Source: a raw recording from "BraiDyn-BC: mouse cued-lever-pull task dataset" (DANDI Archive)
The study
25 water-restricted, head-fixed mice were trained over 15 sessions to pull a lever with the right forelimb within 1 s of a tone and hold it for water. Cortex-wide calcium imaging was combined with behavioural recording, also at rest and during sensory stimulation under anaesthesia.

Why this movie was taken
It is one excerpt of many task sessions, not chosen for its content: training day 15, female VG1-GC#129 (VGluT1-Cre::Ai162, 175 days), awake. GCaMP6s in excitatory neurons reports population calcium, not single cells, through the intact skull. Left panel: blue-excited fluorescence, fixed contrast. Right panel: blue minus violet dF/F against each pixel's 25th percentile in this clip, -5.2% (black) to +25.7% (white); some blood-flow signal may remain on vessels. Olfactory bulbs top, visual cortex bottom, left hemisphere left. 199 frames, 0-59.4 s, about 0.3 s each (9 raw frames averaged), so faster events are blurred. Scale not recorded. Tones (0.2 s) at 3.8, 31.1 and 53.1 s, each followed by too short a pull, no water. Longest pulling bouts 3.9-7.4, 32.0-35.8, 53.5-56.8 s; brief pulls between. Licks 4.1-4.4, 31.5-32.5, 53.4-53.8 s. Load-sensor body movement (session average 1) is 2.3-3.6 in the 2 s bins spanning 4-8, 32-36 and 54-58 s, otherwise 1.0 or less.

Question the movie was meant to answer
Does activity across the dorsal cortex change around tones, lever pulls, licking or body movement, and if so where and when?

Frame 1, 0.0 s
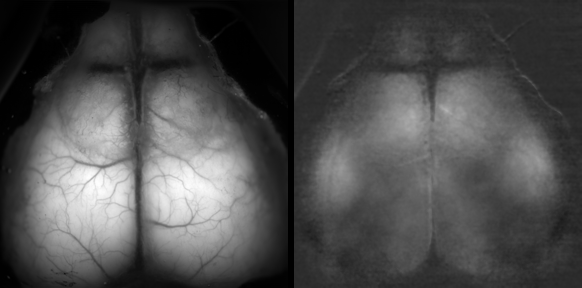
The dorsal cortex is already active before the first tone. Its excitatory neurons carry GCaMP6s, which brightens as spiking and synaptic input raise their calcium; each point sums many cells and their processes, probably mostly in the upper layers. In the fluorescence view both hemispheres lie behind the olfactory bulbs, crossed by surface vessels and split by the midline sinus. In other mouse work, frontal motor areas help plan and drive forelimb and licking movements, somatosensory areas lateral and behind them receive touch and body-position signals, and retrosplenial and visual areas lie further back. Callosal links and shared arousal often make the hemispheres act together. The test is whether a tone, pull, lick or body movement recruits particular areas or the whole sheet.

Now calcium is raised most in medial frontal cortex on both sides (about 14%) and nearly as much in paired lateral patches, probably face or whisker somatosensory cortex (about 12%). Parietal and posterior cortex stays lower. This regional pattern argues against a uniform arousal wave. A brief lever pull is recorded at 0.0 s, so frontal drive to the forelimb and feedback from the movement could both contribute, even though average body movement is low; small whisker or face movements are not measured here. Thin streaks along vessels and midline probably reflect residual blood-flow or motion signal.

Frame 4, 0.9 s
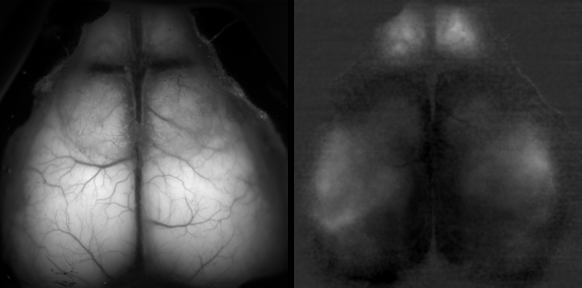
The olfactory bulbs switch on together just after a brief lever pull at 0.0 s, while cortex along the midline falls quiet. Bulb calcium jumps on both sides between 0.0 and 0.3 s, peaks at about 12% by 0.6 s and stays high with a patchy texture. Mitral and tufted cells, which can express VGluT1, are the likely source, perhaps driven by a sniff that goes with the movement, or by an odour; breathing is not measured here.

The lateral somatosensory patches also strengthen at first and then fade more slowly than medial cortex. On the left, the activity extends backward and leaves a small focus at its posterolateral edge by 0.9 s, with no clear match on the right. Touch and body-position input from the pull, or an accompanying bout of sniffing and whisking, could explain both bulb and lateral activity.

Medial frontal and retrosplenial cortex drop steadily to near or below baseline. This probably reflects reduced firing plus GCaMP6s decay, but does not prove inhibition, and vessel streaks turning from bright to dark suggest some blood-flow or motion contribution. No tone has sounded yet, so these changes are not tone-evoked.

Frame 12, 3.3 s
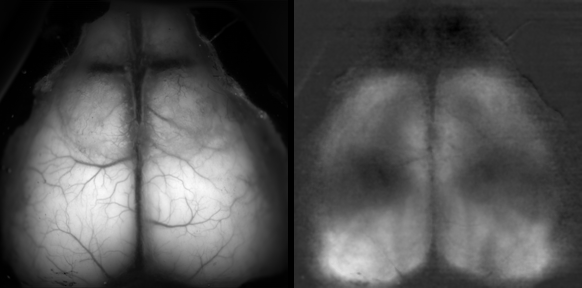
Cortical activity shifts from the lateral somatosensory areas to a midline, frontal and visual network, all before the 3.8 s tone. Bulb and lateral calcium remain raised at 1.2 s, while posterior cortex falls to its lowest, then both largely subside by 1.8 s. Their shared decline fits the end of the movement recorded at 0.0 s, and of any sniffing and whisking that went with it.

Retrosplenial cortex recovers on both sides from 1.5 s, with medial frontal cortex only weakly active until both step up to about 7% at 2.7 s. The visual areas follow less steadily: the left activates briefly at 1.5 s (about 10%) with little on the right, both are low by 2.4 s, then both rise steeply at 2.7 s and become the strongest regions at 3.3 s, the left more than the right (about 19 and 12%). Anterolateral frontal cortex joins this last rise from 3.0 s, but paired patches, probably limb or trunk somatosensory and parietal cortex, stay low.

No pull, lick or raised body movement is recorded between 0.1 s and the tone, so this is probably a spontaneous shift in network state, perhaps with anticipation, movement preparation or an arousal change. Residual blood-flow signal could contribute.

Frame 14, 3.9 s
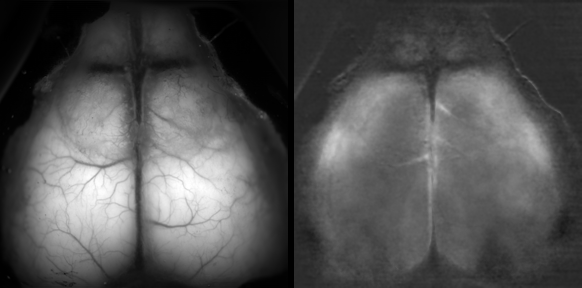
Around the first tone and the start of the pull, the cortex switches from the visual-midline pattern to a bilateral anterolateral one. Anterolateral frontal cortex is already climbing at 3.0-3.3 s, followed by the lateral patches, before the tone at 3.8 s. Visual calcium drops sharply by 3.6 s, while frontal and lateral activity spreads backward along both hemispheres. By 3.9 s it is strongest in paired lateral patches, probably mouth, face or whisker somatosensory cortex, with a compact left focus leading. The bulbs rise from their low, retrosplenial and medial cortex begins to fall, and the low parietal patches approach their surroundings.

Orofacial movement or its preparation probably drives the lateral patches, since licking starts at about 4.1 s. The left forelimb area, opposite the pulling limb, does not stand out. Because the first rise precedes the tone, the switch cannot be called purely tone-evoked; preparation or anticipation must carry part of it.

The visual drop is present in the uncorrected fluorescence too, and blood flow in mouse visual cortex lags activity by close to 1 s [PMC4922613], so falling activity is likelier than a blood-flow change. Sharp bright vessels and skull edges at 3.9 s suggest brain or head movement, so fine midline changes are uncertain.

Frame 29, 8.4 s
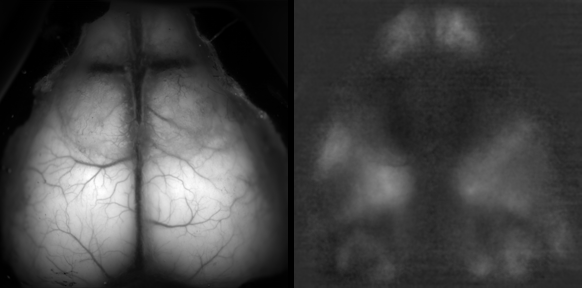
During the pull and body-movement bout, sensory cortex is recruited widely on both sides, then shuts down region by region. By 4.8 s the lateral face or whisker patches strengthen, and the earlier low patches, probably limb, trunk or barrel somatosensory and adjoining parietal cortex, join them. Posterior midline and visual areas stay lower. The bulbs climb to a peak near 5.4-6.0 s, perhaps with sniffing.

Licking stops at 4.4 s, yet the left lateral focus persists past 7 s, longer than slow GCaMP6s decay readily explains. Continued whisking or face movement is therefore likelier than licking alone. The bilateral pattern fits whole-body movement and touch better than a purely right-forelimb command.

Frontal activity wanes from 4.8 s, while the pull continues, and medial frontal cortex is at or below baseline by 7.8 s. The posterior somatosensory patches fade last, the left slightly stronger at 8.4 s. Midline streaks vanish between 6.9 and 7.8 s, around pull end, supporting a motion or blood-flow origin.

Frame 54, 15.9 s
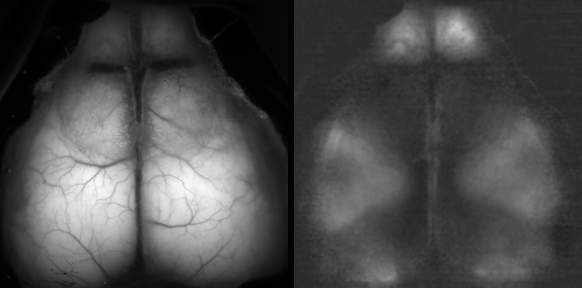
Between trials, with no tone or licking and average body movement low, the cortex keeps returning to the bulb-plus-somatosensory pattern, each time just after a brief lever pull. The paired posterior somatosensory patches outlast the long pull and revive slightly after a pull at 9.2 s, with the bulbs peaking at 9.9 s, while a left lateral spot, probably in barrel cortex, dips below baseline. By 11.1 s the bulbs and posterior cortex have dropped too. After the next pull, at 11.6-11.8 s, the bulbs and a broad, triangular somatosensory territory rise together on both sides, peak near 12.3 s and wane; after a pull at 15.2 s they rise again, peaking at 15.6-15.9 s.

Even a 0.1-0.2 s pull therefore goes with much of the territory recruited by the long pull, at about half its strength. Touch and body-position input from the movement is a likely drive, perhaps with sniffing and whisking; at 9.6 s the bulbs were active without the left barrel area, so the partners are not always the same.

At 13.5-14.7 s, with no pull, left visual cortex is active while the right is low, so shared arousal alone cannot explain the pattern; by 15.9 s both posterior edges are raised. A midline streak flashes with each pull, as expected of residual movement signal.

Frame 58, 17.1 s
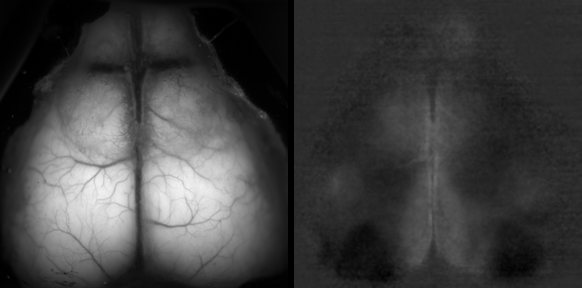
The cortex swaps its lateral somatosensory pattern for a midline one within about a second, with no tone, licking or new pull. The somatosensory territories fade on both sides by 16.5 s, just over a second after the brief pull at 15.2 s, leaving only a faint left lateral focus. The bulbs follow, the right outlasting the left, which fits movement-related input, and any sniffing and whisking with it, coming to an end.

From 16.8 s retrosplenial and medial frontal cortex rise together on both sides, clearest at 17.1 s. In other mouse studies, these areas often co-activate as a midline network that alternates with sensorimotor cortex. The sequence resembles 1.2-2.1 s, which also followed a brief pull, so it is probably a recurring return from a movement state to an internal one.

Visual cortex does the opposite: its activity collapses to a low in paired patches by 16.8-17.1 s, a small right medial strip lasting longest. Visual and retrosplenial areas can therefore separate, so my 3.3 s grouping was not a fixed network. The visual drop is as large in the uncorrected fluorescence and faster than the roughly 1 s lag of cortical blood flow [PMC4922613], so falling activity is its likelier cause.

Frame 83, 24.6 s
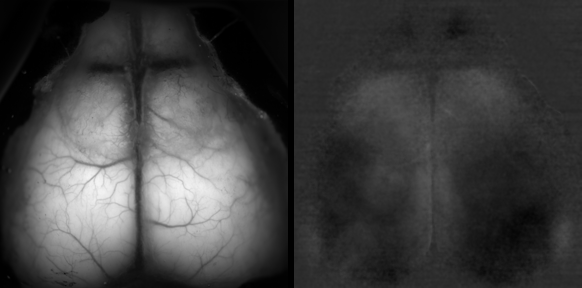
With no tone or licking, and average body movement low, the cortex cycles from its midline network through somatosensory and visual states and back, and brief lever pulls mark two of the turns. By 18.0-18.3 s medial frontal and retrosplenial cortex are active together on both sides, with a brief left visual burst, while the bulbs and paired limb/trunk somatosensory patches are low. A brief pull at 18.5 s is followed by lateral somatosensory activity on both sides at 18.6-18.9 s and by a bulb peak at 19.2 s. By 19.5 s the midline network has collapsed, the left limb/trunk territory falling below baseline as right visual cortex rises. Visual activity is bilateral at 21.0 s and mainly left at 22.2 s. It is patchy, strongest around a lower centre, perhaps in higher visual areas bordering primary visual cortex.

During and after a pull at 22.4-22.8 s the limb/trunk somatosensory patches activate with the bulbs, which peak at 23.4 s. Lateral face cortex is not prominent, and the left patch reaches about twice the right (12 and 6%), as right-forelimb use would predict, though both sides respond. By 24.6 s frontal and retrosplenial activity returns weakly and the bulbs fall. The bulbs keep rising after pulls while their cortical partners change, which weakens my sniff-whisk coupling idea and favours movement or linked breathing.

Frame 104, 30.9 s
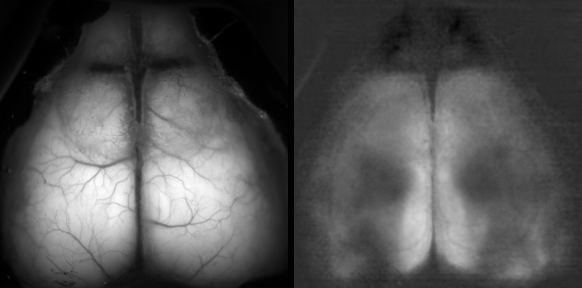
The cortex moves from a frontal pattern through lateral, posterior and compact somatosensory activity into its strongest midline state so far, which builds before the second tone at 31.1 s. Anterolateral frontal cortex flares alone on both sides at 24.9 s (about 9%), its clearest activation away from the long pull. Lateral somatosensory cortex and the posterior visual margins follow, raised at 25.5-26.1 s around a brief pull at 25.7 s, with a weak bulb rise. After another brief pull at 26.9-27.1 s the bulbs peak at 27.3-27.6 s with two compact foci, probably hindlimb or trunk somatosensory cortex, while frontal cortex is below baseline; the movement and any posture shift with it probably drive this. Left visual cortex dominates at 28.8 s, again without an equal right partner.

No pull is recorded between 27.1 s and the tone. In this still period retrosplenial and then medial frontal cortex rise on both sides, clearly by 30.0 s, while the limb/trunk areas and bulbs stay low. By 30.9 s activity spreads through frontal and lateral cortex, strongest in retrosplenial cortex (about 17%). The rise precedes the tone, so the tone did not start it, though the last average may catch tone onset. The similar pattern at 3.3 s suggests quiet waiting or anticipation; the midline state at 18.3 s had no tone after it, but was soon followed by a brief pull.

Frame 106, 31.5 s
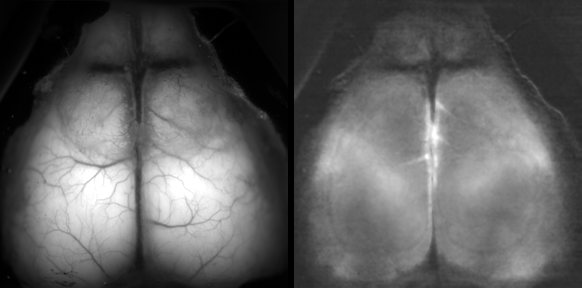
Within about half a second of the second tone, the cortex swaps its midline state for a bilateral somatosensory one, much as it did around the first tone. At 31.2 s the low limb/trunk patches have already risen to near the level of their surroundings, while retrosplenial calcium is fading. By 31.5 s retrosplenial cortex no longer stands out. Paired lateral patches, probably mouth or face cortex, lead, and from each an oblique band reaches back toward the midline, probably through limb and trunk areas.

The first changes precede the recorded licks (from 31.5 s) and the pull (32.0 s), and no earlier pull follows the tone, so a tone response or movement preparation is plausible. The left band is slightly stronger, as right-forelimb use would predict, but the pattern remains mainly bilateral.

The bulbs also rise, perhaps with sniffing. Bright midline vessels and skull edges suggest head or brain movement. Retrosplenial calcium, however, declines gradually from about 17 to 6% over 1.2 s while the somatosensory areas rise, so its fall is probably mostly reduced firing plus GCaMP6s decay, not artefact.

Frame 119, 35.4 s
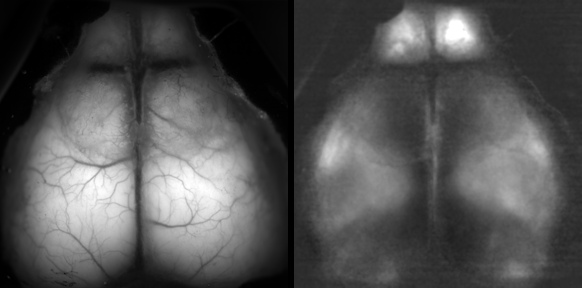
The second pull and body-movement bout recruits nearly the same bilateral sensory pattern as the first, so this response is repeatable. By 32.1 s, as the long pull begins and licking continues, the lateral mouth or face patches and the limb/trunk areas strengthen together, with anterolateral frontal cortex. They stay high at 32.7 s, while posterior retrosplenial and much of visual cortex fall low.

Frontal activity drops by 33.6 s although the pull continues, which fits greater involvement in starting movement than in sustaining it. The somatosensory areas fade more slowly, probably maintained by touch and body-position input. A compact left lateral focus stands out at 34.8-35.4 s, over 2 s after the last lick, again favouring continued face or whisker movement, though right-forelimb input cannot be excluded.

The bulbs climb later, by 32.7-33.6 s, then stay high, the right more strongly, perhaps through sustained sniffing. The midline vessel signal mostly fades by 33.6 s, mid-pull, so my earlier link to pull end does not hold.

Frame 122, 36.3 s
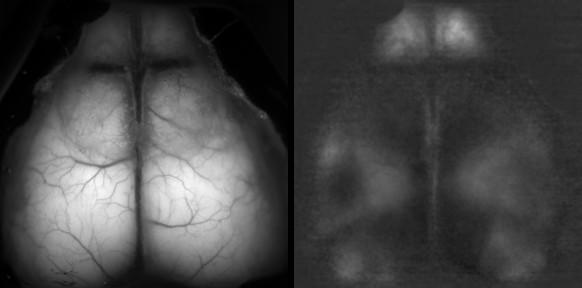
As the second pull ends at about 35.8 s, the sensory cortex stands down on both sides, probably because touch, body-position and face-movement input falls away. The fade is already visible at 35.7 s and continues smoothly to 36.3 s, as expected when firing drops and GCaMP6s then decays. Lateral face or whisker cortex loses most, with the right focus nearly gone and a weak left one surviving. The limb/trunk somatosensory patches outlast their surroundings, as after the first pull.

Within the left somatosensory territory, a compact spot, probably in barrel cortex, falls to about baseline or slightly below, while the matching right area stays higher. A similar left dip followed the first pull, so it may be a repeatable post-movement feature, through reduced whisker input or local inhibition; blood flow could also contribute.

Visual cortex departs from the general decline: a small left focus emerges and a broader right patch persists, perhaps starting another posterior state. The bulbs decline but remain most active, so their drive outlasts the pull.

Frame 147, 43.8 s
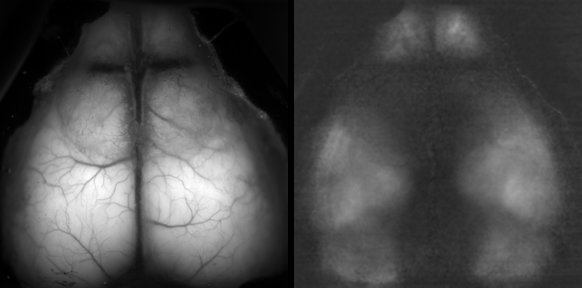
With no tone or licking, and average body movement low, sensory cortex and olfactory bulbs twice fall quiet and reactivate together, each time with a brief lever pull. Both are low at 37.5 s, raised at 38.4-38.7 s after a pull at 38.2 s, low again at 40.2 s and widely active by 41.4 s during a pull at 41.1-41.8 s. Movement-related touch and body-position input, perhaps with sniffing and whisking, therefore explains this shared timing better than a purely spontaneous switch. Right visual cortex starts earlier, climbing from 37.5 s to about 13% at 38.1 s while the left stays low.

The quiet states differ: 37.5 s leaves weak midline and right visual activity, whereas at 40.2 s left barrel cortex and a band toward visual cortex fall below baseline while posterior retrosplenial and right visual areas stay mildly raised. This deeper left dip comes about 2 s after the brief pull, so it could again be the post-movement feature I proposed; inhibition or blood flow could contribute.

After the broad 41.4 s activation, which includes visual cortex, activity narrows to a strong left lateral focus at 42.6 s, probably face cortex, after the pull has ended. By 43.8 s posterior barrel territory strengthens on both sides and the bulbs rise again, following another brief pull at 43.5 s.

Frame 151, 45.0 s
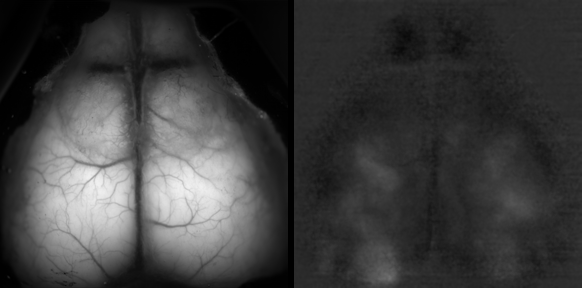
The sensory cortex and olfactory bulbs shut down together for a third time since the second long pull, with no tone or licking and no raised body movement. The shutdown comes about 1-1.5 s after the brief pull at 43.5 s, so it probably marks the end of movement-related input, with any sniffing and whisking ending alongside; neither is measured. Somatosensory activity retreats from its lateral, probable face and whisker edge. By 44.7 s it is reduced mainly to paired inner patches, probably limb or trunk cortex, with weak barrel activity behind them. The left bulb fades by 44.4 s, the right holds until 44.7 s, and both are below baseline by 45.0 s, repeating the right-bulb lag at 16.5 s.

Anterolateral frontal cortex also dips below baseline on both sides at 44.7 s, through lower firing or perhaps blood flow.

Visual cortex does not follow one shared course: the right patch leads at 44.4-44.7 s, then fades as a left posteromedial focus becomes the strongest. Local visual drive or independent internal activity is likelier here than uniform arousal.

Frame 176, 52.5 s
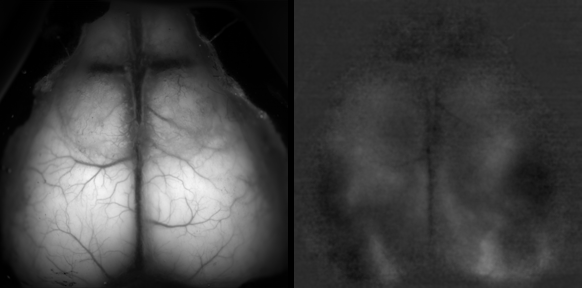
Before the third tone, with no licking and average body movement low, the cortex twice alternates between a midline state and a bulb-plus-somatosensory state, and a brief lever pull separates the two states each time. At 46.2 s medial frontal and, more weakly, retrosplenial cortex are active while the bulbs and limb/trunk patches are low and visual cortex is deeply suppressed, especially on the right. After a pull at 46.5 s the bulbs and compact limb/trunk foci rise, peaking near 47.1 s, and by 47.4 s frontal cortex is below baseline, closely repeating 27.6 s. The midline state returns at 48.6 s with left visual activity.

After a pull at 49.4 s the bulbs rise again by 50.1 s, but the left limb/trunk band now clearly exceeds the right, which soon falls well below baseline. Contralateral input or drive for the right forelimb could explain this, although such a bias did not accompany most brief pulls. In both cycles the bulbs track limb/trunk cortex more than face cortex, so movement-linked arousal or breathing fits better than sniff-whisk coupling alone.

Most cortex is low by 51.3 s. At 52.5 s frontal, inner somatosensory and posterior visual areas are modestly raised, while right barrel cortex is low. This lacks the strong retrosplenial activity seen before the second tone, weakening my anticipation idea.

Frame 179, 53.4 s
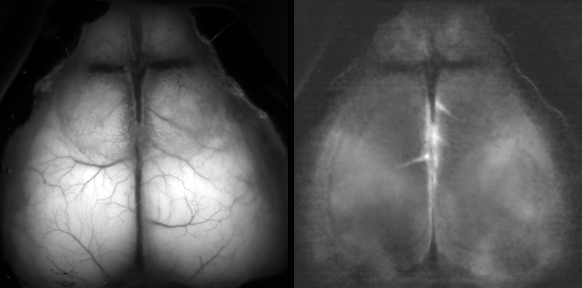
Within about 0.3 s of the third tone, the cortex again moves into a bilateral somatosensory state, so this switch has now accompanied all three trials. Up to 52.8 s the olfactory bulbs are low, frontal and right retrosplenial cortex are modestly active, and narrow visual foci persist. At 53.1 s calcium first rises broadly across posterior cortex, including both visual areas; this average may include the tone, so arousal or a tone response is possible. By 53.4 s left visual cortex is low again, while both lateral territories, probably face, limb and barrel cortex, rise with the bulbs.

Licking starts at 53.4 s and the longest pull at 53.5 s, so movement or its preparation probably contributes. The left band shows no clear right-forelimb bias. No strong retrosplenial state preceded this switch, so that state is not required for it.

Bright midline vessels, skull edges and a slightly raised background suggest motion, so the overall size of the rise is uncertain; the regional contrast is more trustworthy.

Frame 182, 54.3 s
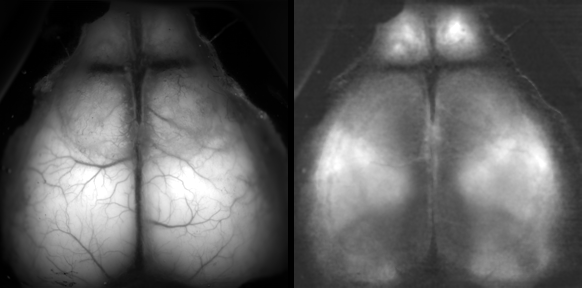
The third pull and body-movement bout recruits the same bilateral sensory pattern as the first two, so this is now the movie's most repeatable task-related response. Between 53.4 and 54.3 s, lateral mouth or face cortex and the limb/trunk somatosensory areas strengthen steadily on both sides. They keep rising after the last lick at 53.8 s, which fits touch and body-position input from the ongoing movement, although slow GCaMP6s could carry over some licking activity. The hemispheres stay nearly matched, again showing no clear right-forelimb bias.

Anterolateral frontal cortex rises more modestly, while medial frontal and retrosplenial cortex remain weak. Visual cortex is split: its posterior margins are raised on both sides, but the zone bordering somatosensory cortex stays low.

The olfactory bulbs climb steeply after 53.7 s, perhaps with sniffing. The midline vessel signal peaks at 53.7 s and largely fades by 54.3 s while sensory calcium still grows, so the onset motion or blood-flow artefact I cautioned about cannot explain the regional rise.

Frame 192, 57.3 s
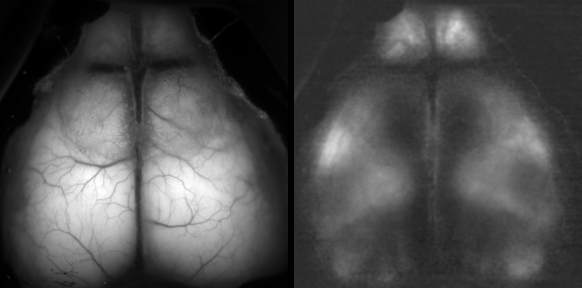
The third pull ends at 56.8 s and the broad somatosensory state breaks up, as after the first two pulls, probably because touch and body-position input falls away. From 54.9 to 56.7 s, while the animal still pulls, the somatosensory territories weaken only gradually on both sides. By 57.3 s most of their outer part has dropped, leaving the limb/trunk patches.

The left lateral focus instead holds at about 19% through 57.3 s, 3.5 s after the last lick, while its right counterpart falls to about 13%, so it stands out more sharply. Its recurrence late in each bout suggests right-sided face movement, though lever release by the right forelimb remains possible. Right barrel cortex falls more clearly than left, so the post-pull dip is not specifically left-sided, as I had proposed.

Medial frontal cortex declines toward baseline, while a small right visual focus outlasts its surroundings. The bulbs peak at 56.7 s, then fall, perhaps as sniffing eases. The midline vessel signal returned at 54.9-55.8 s while somatosensory calcium waned, further separating the two.

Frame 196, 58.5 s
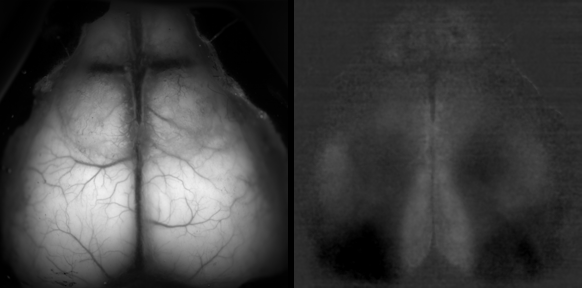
The cortex leaves the post-pull sensory state and returns to a midline one, with retrosplenial cortex rising on both sides as somatosensory and visual cortex fall. The limb/trunk patches fade largely by 57.9 s and the left lateral focus more slowly, still weakly visible at 58.5 s. The bulbs subside to near baseline alongside them, which fits movement-related input and sniffing ending together; recorded body movement is also back at average or below after 58 s.

The visual areas shut down in sequence. The left falls below baseline by 58.2 s while right posterior cortex and a right medial strip are still active, then the right collapses by 58.5 s, from about 5 to -3% within 0.3 s. The uncorrected fluorescence falls by the same amount, and cortical blood flow lags activity by close to 1 s [PMC4922613], so blood flow is an unlikely main cause; an abrupt stop in firing, with calcium settling toward a true rest below this clip's reference level, fits better.

Retrosplenial cortex emerges just then, nearly matched across hemispheres, with weaker medial frontal activity. The pairing with low visual cortex repeats 17.1 and 46.2 s, supporting a recurring internal switch rather than a tone response.

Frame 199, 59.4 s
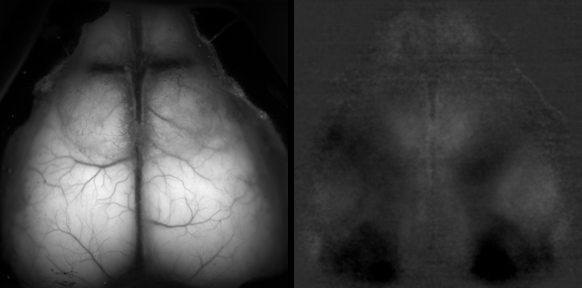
The midline state comes apart: retrosplenial cortex fades while medial frontal cortex strengthens on both sides. Retrosplenial calcium is still clear at 58.8 s but close to baseline by 59.4 s, when paired medial frontal patches, probably secondary motor cortex, stand out. I have treated these areas as one midline network, but here they separate, so they are better seen as loosely coupled.

Visual cortex reaches its low on both sides at 58.8 s, then partly recovers from its outer margins, leaving deep medial patches. Reduced firing, inhibition or blood flow could each contribute. The left lateral focus disappears by 59.1 s, and right barrel territory then rises more than left, perhaps with left-sided whisking.

No tone, licking, pull or raised body movement accompanies this. Across the movie, the three trials share broad bilateral sensory recruitment, but tone, licking and pulling overlap too closely to separate. Weaker versions of the same bulb-plus-somatosensory pattern followed brief pulls between trials without tone or licks, so movement linked to pulling is enough for it. The midline and visual changes, like those here, show no such simple link to the recorded events and are better evidence of ongoing internal activity.

